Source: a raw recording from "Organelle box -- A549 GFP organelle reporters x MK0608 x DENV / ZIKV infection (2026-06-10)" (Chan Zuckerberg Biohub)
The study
Live A549 human lung adenocarcinoma cells carry one GFP organelle marker and one mCherry virus reporter. They are filmed with or without virus, in DMSO (vehicle) or MK-0608, an inhibitor of viral genome replication.

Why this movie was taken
It is one of 16 fields of the Zika virus plus DMSO arm (well C4), to be compared with uninfected and MK-0608-treated wells; it was not chosen for what it shows. Top left: GFP-SEC61B, an endoplasmic reticulum marker. Top right: label-free phase, one plane. Bottom left: mCherry pAL17, a ZIKV translocation sensor; from general knowledge, not the record, such sensors are anchored in the ER and move into the nucleus once cut by the viral protease. Bottom right: merge, GFP green, mCherry magenta. Spinning-disk confocal, 0.352 µm per pixel. Only 4 frames, at 0, 6, 12 and 18 h after the first; filming began a few hours after virus was added, dose not given. GFP is a maximum projection that may not span the whole cell depth. Fluorescence is shown at gamma 0.7 and fixed contrast; the brightest parts can saturate. Bleaching, drift and focus are uncorrected. Cells can move, divide or detach unseen between frames.

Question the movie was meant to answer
Do the ER marker, the virus sensor and the cells' appearance change over 18 h in the virus-exposed, vehicle-treated well, and if so how, when and in which cells?

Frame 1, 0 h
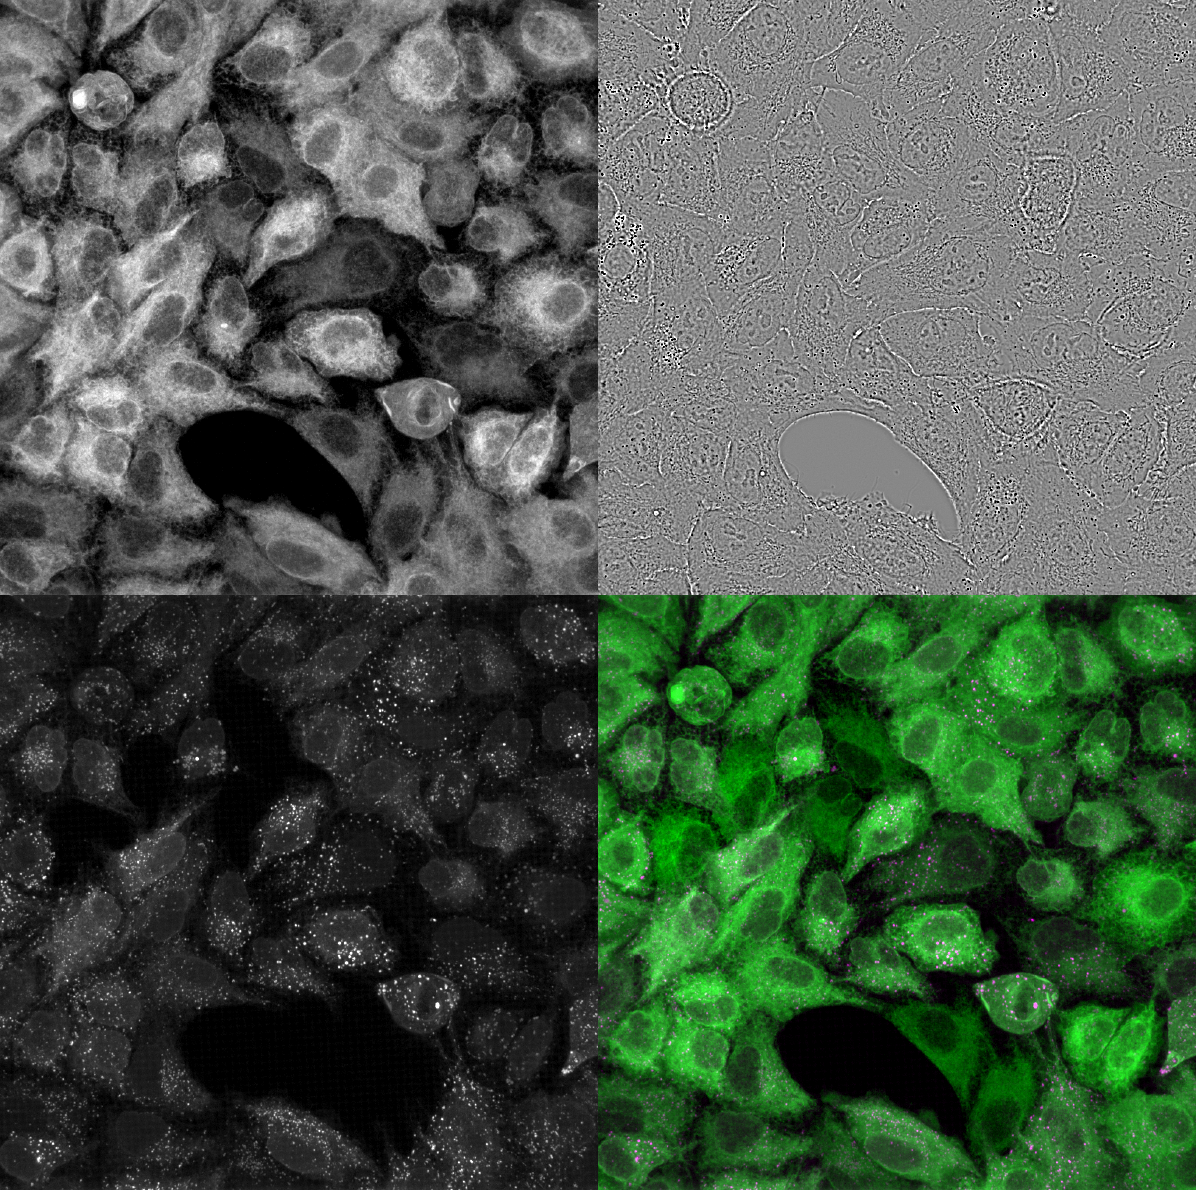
These A549 lung epithelial cells carry a readout of the organelle Zika virus depends on. SEC61B belongs to the translocon, the channel that passes new proteins into the ER. From other work, flaviviruses translate their polyprotein at this membrane, cut it with the NS2B-NS3 protease and fold the ER into replication compartments. The pAL17 sensor should sit on the ER until that protease releases its mCherry to the nucleus. Nuclear mCherry would therefore report viral protein production, while a reorganised ER would suggest membrane remodelling. With vehicle only, replication is not blocked.

Hours after exposure, most cells still look uninfected or too early to tell. Their ER is a fine network, dense around the nucleus and thinning outward, with the nuclear envelope outlined. Cells are spread in a nearly confluent layer with one open gap. The sensor is dim in the cytoplasm with bright puncta, probably lysosomal or aggregated reporter; some nuclei show a faint haze, but none stands out strongly. Several ER-labelled cells, including those bordering the gap, have almost no sensor, so they could not report infection. One rounded cell with a bright ER clump, and another contracted beside the gap, may be stressed, dying or, for the first, dividing; infection cannot be assigned.

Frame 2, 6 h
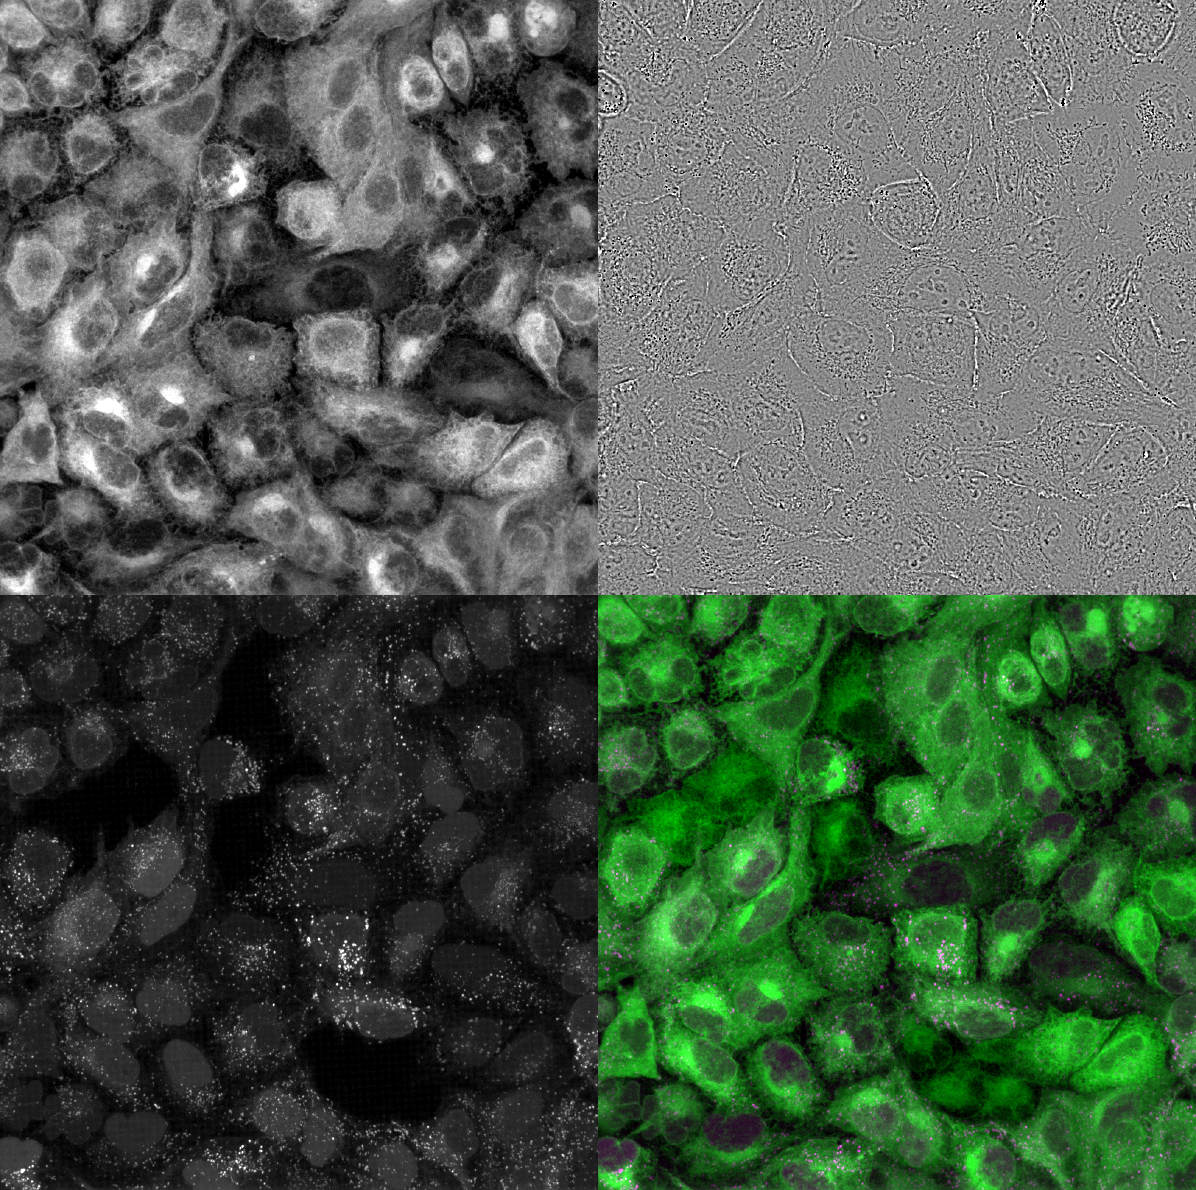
ER remodelling is the clearest change of these six hours. About 20 compact, bright SEC61B masses now sit beside nuclei, often in an indentation, against about three at the start, while a thinner network remains outside them. In other work, Zika gathers most of the ER into one such compartment beside the nucleus (PMC8699624), so viral remodelling is the likely cause, though general ER stress could look similar.

Zika protease activity is probably just becoming detectable. The pAL17 sensor fills roughly eight nuclei with a smooth haze clearly brighter than the surrounding cytoplasm, as expected if NS2B-NS3 has cut it from the ER. Fainter nuclear haze elsewhere is ambiguous, because uninfected cells show it too. Its puncta persist, so they do not report cleavage.

Several cells show both changes, but many with an ER mass have little nuclear sensor, so remodelling may precede cleavage or the sensor may need longer to accumulate. In a few spread cells with very faint ER label, the nuclear sensor stands out mainly because the ER is dim; its level is still ordinary. A cluster of spread cells keeps an even ER and little nuclear sensor. Infection is therefore probably unsynchronised.

The layer is still motile enough to have closed the gap, and no widespread detachment is evident. Sensor-poor cells still cannot report cleavage.

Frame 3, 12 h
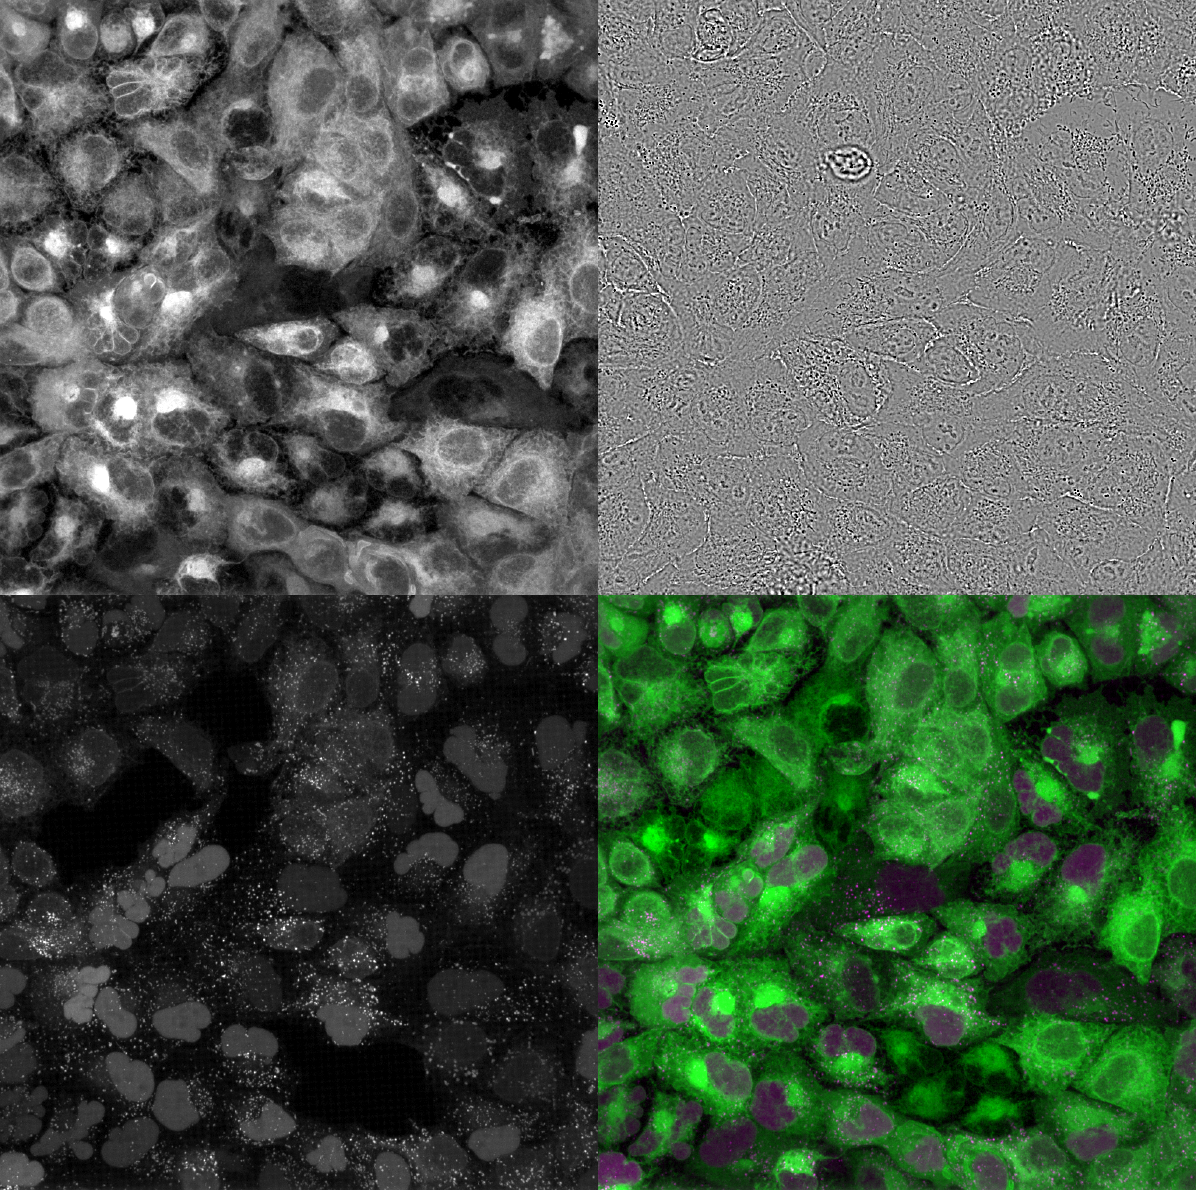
Zika protein production has probably risen sharply and reached more cells: strongly pAL17-filled nuclei increase from roughly eight to about 29, and they are brighter. The sensor haze in the cytoplasm has thinned at the same time, as expected if NS2B-NS3 is cutting it from the ER and releasing it to the nucleus.

Many of these cells also reshape the nucleus, which becomes kidney-shaped or multilobed, often with a rounder SEC61B mass in the concavity and ER strands running between lobes. Some nuclei were already notched at 0 and 6 h, so the change is one of number and degree. In other work, Zika gathers its replication membranes beside the nucleus with reorganised microtubules and the nucleus typically bends into a bean shape around them (PMC8699624), so the mass, or the forces that gather it, may be indenting the nucleus; failed division could also leave lobed or multiple nuclei. Outside the masses, the ER often thins into a coarse, open mesh, suggesting membrane is drawn inward.

Some sensor-poor cells now carry the same compact masses, so the ER suggests infection where pAL17 cannot report it. The even-ER cluster still has weak nuclear sensor and is probably uninfected or delayed; its cells are now smaller and more crowded, so they have probably divided or been joined by neighbours. One small, refractile rounded cell may be dying, but the layer remains largely attached.

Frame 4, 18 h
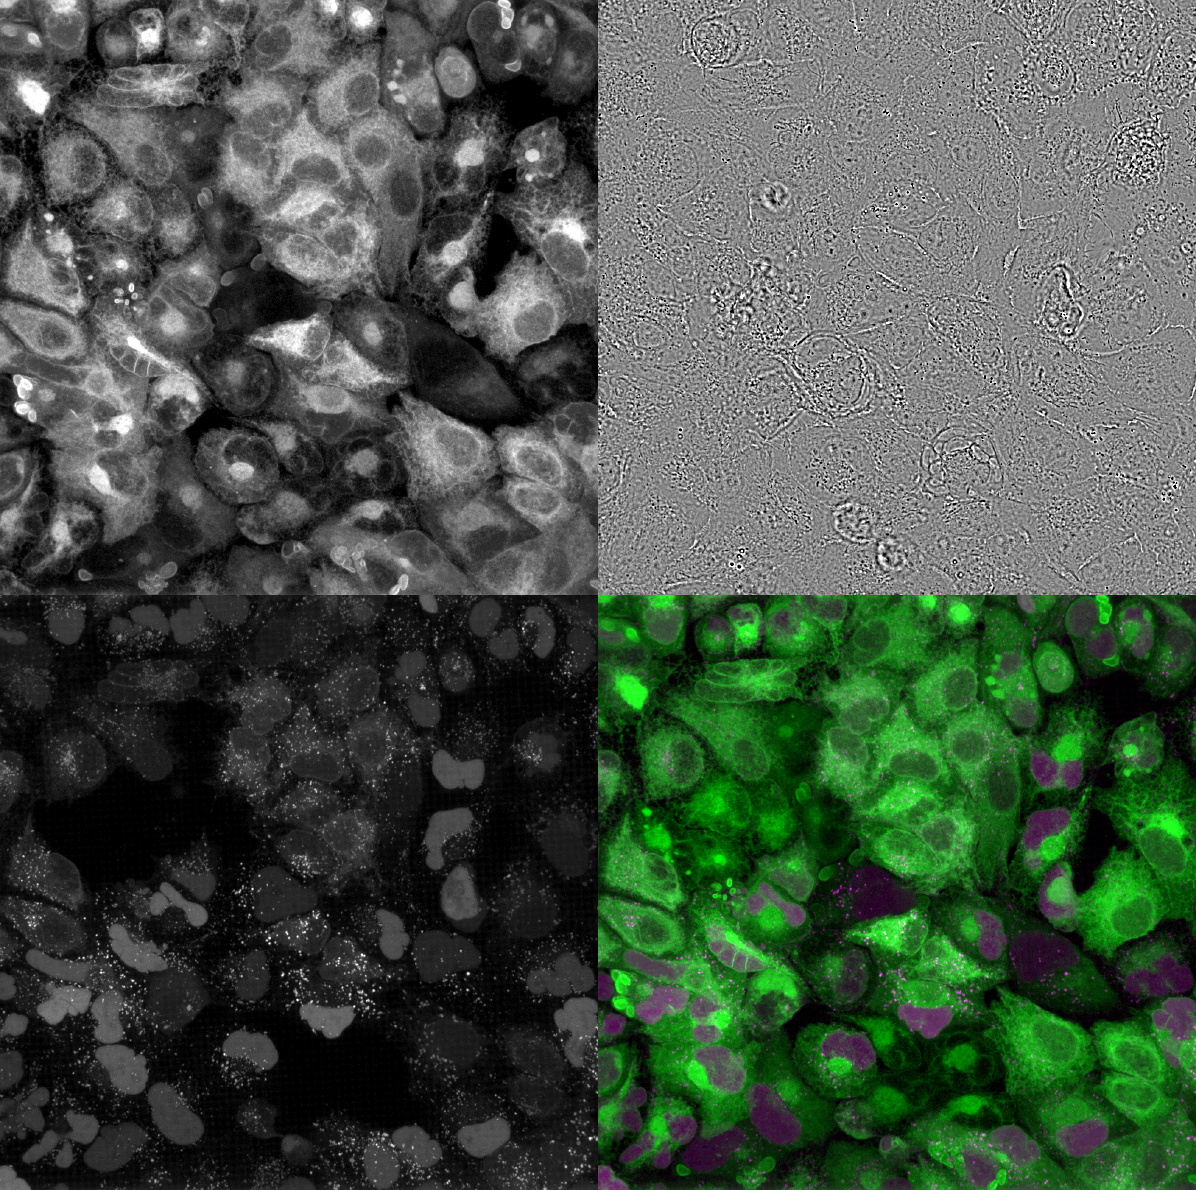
Zika protease activity probably continues in cells already infected, while recruitment of new cells slows. Strongly pAL17-filled nuclei rise only from about 29 to 36, but they keep brightening: of eleven sensor-filled nuclei that can be followed by position since 12 h, nine gained signal, with a median change near 25% across all eleven. Cytoplasmic sensor thins further around them, which fits continued release from the ER. Losses and movement could mask new infections.

Some cells now look damaged. Several are rounded or contracted and coarsely granular in phase, refractile debris has appeared, and small SEC61B-rimmed bodies lie in clusters among the cells. At least one contracted, refractile cell has a sensor-filled nucleus, so infection may be killing it; in other work, Zika-infected A549 cells died more often than uninfected neighbours (PMC5850402). The rimmed bodies are probably ER-bounded vesicles or fragments of dying cells. Occasional rounded cells and rimmed bodies also occur without virus, so ordinary turnover contributes.

Compact ER masses persist, some cupped by crescent-shaped nuclei, which supports a link between mass and indentation. However, a nucleus with little sensor is also deeply folded, so deformation alone does not prove infection. The even-ER cluster is now tightly packed, yet its sensor still outlines the nuclear envelope and ER rather than filling the nucleus, so little cleavage has occurred there. Most of the layer remains attached.

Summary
Zika translates its polyprotein at the ER. From other work, its NS2B-NS3 protease cuts that polyprotein while the virus folds ER membrane into replication sites. Here SEC61B shows the ER's shape, and pAL17 should send mCherry into the nucleus once cleaved. At 0 h most cells had a fine, even ER and little nuclear sensor. By 6 h about 20 compact ER masses sat beside nuclei, against about three before, but only about eight nuclei were clearly sensor-filled. By 12 h that number had jumped to about 29, cytoplasmic sensor had thinned, many nuclei had become kidney-shaped or lobed around the mass, and the outer ER had often thinned to a coarse mesh. By 18 h positive nuclei were only slightly more numerous (about 36) but most kept brightening, while some cells were rounded or granular and SEC61B-rimmed bodies and debris had appeared. Infection was probably unsynchronised: one cluster kept an even ER and uncleaved-looking sensor throughout while becoming crowded, and most of the layer stayed attached.

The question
Yes, all three change, in a subset of cells. ER masses rise mainly between 0 and 6 h and strong nuclear sensor mainly between 6 and 12 h, often in the same cells; nuclear sensor still brightens to 18 h. Nuclear deformation is prominent from 12 h, though some nuclei were notched at the start, and damage is clearest at 18 h. The even-ER cluster changes least, and sensor-poor cells can show only the ER response. Six-hour gaps prevent reliable tracking, and the order seen across the field need not hold in each cell. This field alone cannot attribute the changes to Zika. In the comparison fields viewed, two other Zika-vehicle fields repeated them, two uninfected fields showed few ER masses and no rise in strongly sensor-filled nuclei, and one Zika field with MK-0608 showed little until 18 h, when both signs appeared. That supports a virus-linked change, delayed when replication is inhibited, but the fields are too few to quantify it. Lobed nuclei and occasional rounded cells also occur without virus.

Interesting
1. Nuclei fold around compact ER masses (12 and 18 h). The mass, or cytoskeletal forces gathering it, may deform the nucleus; bean-shaped nuclei beside the Zika ER compartment are known (PMC8699624). The association is fairly sure, the cause is not, since one folded nucleus has little sensor. Test: image lamin, microtubules and viral double-stranded RNA every few minutes, with and without nocodazole, which in that work left the compartment forming but disorganised.

2. The even-ER cluster keeps weak nuclear sensor beside strongly positive cells and grows more crowded. It may be a less permissive clone, interferon-protected or simply infected late. The pattern is fairly sure, the reason a guess. Test: stain for viral envelope protein and interferon-induced proteins, or block JAK signalling.

3. ER masses become common before strong nuclear sensor does. Remodelling may begin at low protease levels, or the sensor may need hours to accumulate to a visible level. The order across the field is fairly sure, the reason a guess. Two cells with fading SEC61B label show the reverse, nuclear sensor about doubling by 12 h without a bright mass, but it stays well below strongly positive nuclei, so infection there is unsure. Test: image every 15 minutes and stain NS3 in the same cells.

